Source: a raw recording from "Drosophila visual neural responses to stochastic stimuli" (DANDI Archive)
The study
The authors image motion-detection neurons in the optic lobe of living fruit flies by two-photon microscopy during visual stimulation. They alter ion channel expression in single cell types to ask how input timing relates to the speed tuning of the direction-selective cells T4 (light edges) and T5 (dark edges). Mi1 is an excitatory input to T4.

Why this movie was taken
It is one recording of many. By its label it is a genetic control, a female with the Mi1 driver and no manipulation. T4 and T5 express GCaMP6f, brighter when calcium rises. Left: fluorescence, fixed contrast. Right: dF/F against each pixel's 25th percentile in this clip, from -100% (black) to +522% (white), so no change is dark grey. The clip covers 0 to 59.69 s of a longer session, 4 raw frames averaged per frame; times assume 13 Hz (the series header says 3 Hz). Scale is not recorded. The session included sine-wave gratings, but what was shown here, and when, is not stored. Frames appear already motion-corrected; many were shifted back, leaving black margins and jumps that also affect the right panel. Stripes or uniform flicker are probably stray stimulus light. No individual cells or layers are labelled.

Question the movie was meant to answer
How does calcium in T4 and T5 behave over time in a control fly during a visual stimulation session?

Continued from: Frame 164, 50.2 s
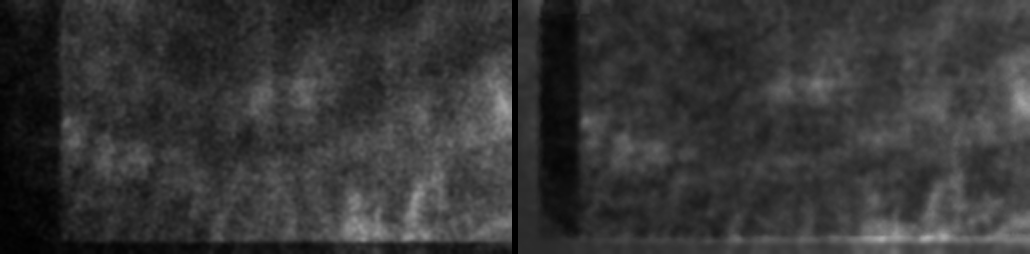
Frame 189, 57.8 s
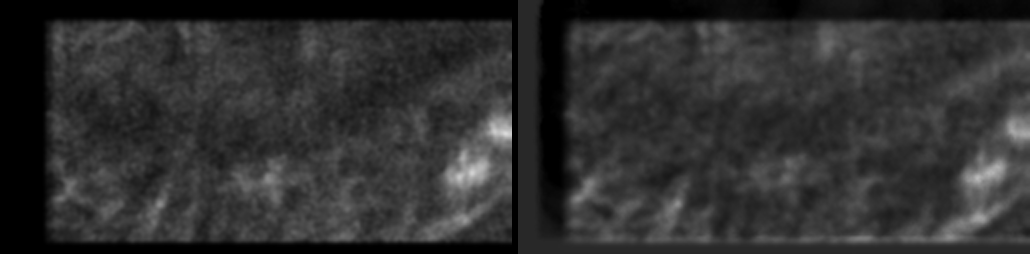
T4/T5 processes return to mostly quiet, local activity, then fire strongly on the side where the last wave began. The strands and edge patch seen at 50.2 s are strongest at 50.5 s and fade by about 51.7 s. Part of the fall spans a registration shift, but it continues through steady frames, as decaying calcium would. A compact spot beside them fades more slowly, by 52.3 s. On the far side, two clusters fire about half a second apart, one at 52.6 s and a stronger one at 53.2 s, and both are almost at baseline by 54.2 s, which fits brief drive and GCaMP6f decay.

At 55.4 s a compact branched group is active on each side. The near one peaks at 56.0 s, and its neighbours toward the margin become much brighter from 56.6 s. A spot at the margin itself had already flashed at 55.1 s, so this is not a simple outward sweep.

The margin clusters stay bright through 57.8 s, suggesting continued or repeated input, and a cluster lower in the centre joins them at 57.2 s. Three of four other control flies also become active at about 57-59 s, so visual drive is likely. A curved strand beside the clusters sharpens over the last frames, where focus probably contributes.

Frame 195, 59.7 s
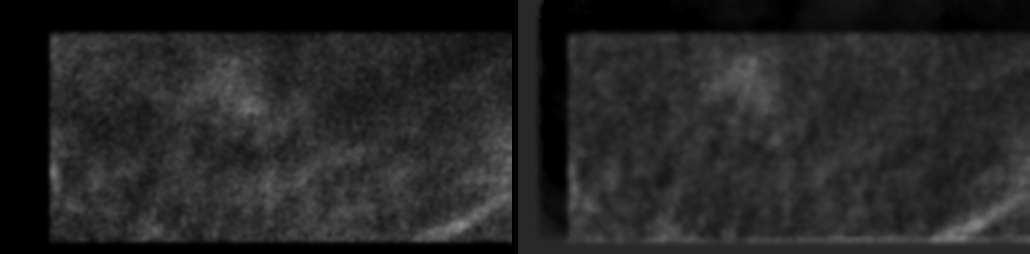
T4/T5 activity passes from the margin clusters to deeper processes, and most of the population is near rest as the clip ends. The margin clusters decline steadily from 57.8 s and are almost gone by 59.4 s, consistent with input ending and GCaMP6f decaying. Meanwhile an oblique band across the neuropil appears faintly at 58.2 s, extends inward by 58.8 s, is strongest at 59.1 s, at about 150% dF/F, and is still over half that level at 59.7 s. The central cluster, already raised at 57.5 s, rises again with a small separate patch at about 58.8 s. These overlapping peaks could come from a stimulus reaching different columns or direction-tuned layers, and activity at this time in three of four other control flies supports that, though spontaneous activity remains possible.

The curved strand at the margin sharpens and blurs in alternate frames and outlasts the clusters, so changing focus probably explains much of its visibility.

Over the minute, this control shows four waves along the neuropil, two in each direction, with brief local responses and quiet between them. The waves are probably stimulus-driven, but without the stimulus record, preferred directions and speed tuning cannot be assigned.

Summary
T4 and T5 are the fly's first strongly direction-selective motion neurons. From other work, they compare the timing of inputs from neighbouring points in space, and their lobula plate axons keep a map of that space [PMC8769539]. GCaMP6f here reports their calcium, probably mainly in fine processes.

The population starts near rest (0.0 s). Small groups then fire and decay within a second or two (7.1-10.2 s). After that, four waves of calcium cross the neuropil, each recruiting neighbouring groups in turn over about 2.5 s. Two run one way (10.5-12.9 and 23.1-25.2 s) and two run back (33.2-35.7 and 45.2-47.7 s). Between them come local or moderately broad responses (16-20, 21-23, 27-31, 36-39, 48-54 s) and about four quiet seconds (40-44 s). Margin clusters are active at 56.6-58.5 s and deeper processes at about 59 s, before most of the field nears rest at 59.7 s.

The best explanation for the waves is a moving edge or bar crossing the map, because four other control flies show waves at the same times and in the same directions. Repeated movement of the tissue still makes many single-frame changes uncertain.

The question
The movie answers this partly. Calcium in this control's T4/T5 processes is mostly low, interrupted by brief responses that often reach 200-500% dF/F. Rises take one to a few frames and falls usually take about a second, or roughly four times longer if the header's 3 Hz is correct. The strongest activity is the four waves. In each same-direction pair the second follows the first by about 12 s. The steadiest frames are 12.0-12.9 s and its decay to 15.1 s, 33.2-34.8 s, and 45.8-46.2 s. The quiet spell shows how little the cells do between responses. The broad rise at 28-30 s builds in fairly steady frames but is not shared by all flies. The match across flies supports stimulus locking of the waves, but the stimulus itself is not recorded here, so preferred directions, speed tuning, T4 versus T5, and any difference from manipulated flies cannot be judged.

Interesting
1. The waves come in two pairs of opposite direction. I am confident of their order, and fairly confident that they are stimulus-driven, since spontaneous spread would not be timed alike in five flies. Each pair could be one edge shown twice, or a light and a dark edge driving T4 and T5 in turn. The stimulus log would decide.

2. Waves in opposite directions tend to use neighbouring strips of neuropil, with those at 33 and 45 s lying deeper than those at 10.5 and 23 s, and the other flies show the same offset. These strips may be adjacent lobula plate layers with opposite tuning. My confidence is moderate, because registration shifts blur the boundary. Mapping direction tuning process by process, with a layer marker, would test it.

3. Some responses coincide with registration jumps, as at 16.3, 29.8 and 46.5 s. Fly movement or arousal might raise T4/T5 activity, since locomotion increases the gain of wide-field motion neurons in other fly recordings [PMC9262929], but a changed focal plane may explain much of this. My confidence is low. A calcium-independent red marker, volume imaging and tracking the fly's behaviour would test it.

4. Active processes surround dark centres (12.3, 23.7, 33.5-34.2 s). These could be tracheae, unlabelled neurites such as large tangential-cell branches, or nuclei. I am moderately sure the surrounding calcium rise is real in the steadier frames, but unsure what the centres are. A z-stack with membrane, nuclear and tracheal markers would identify them.

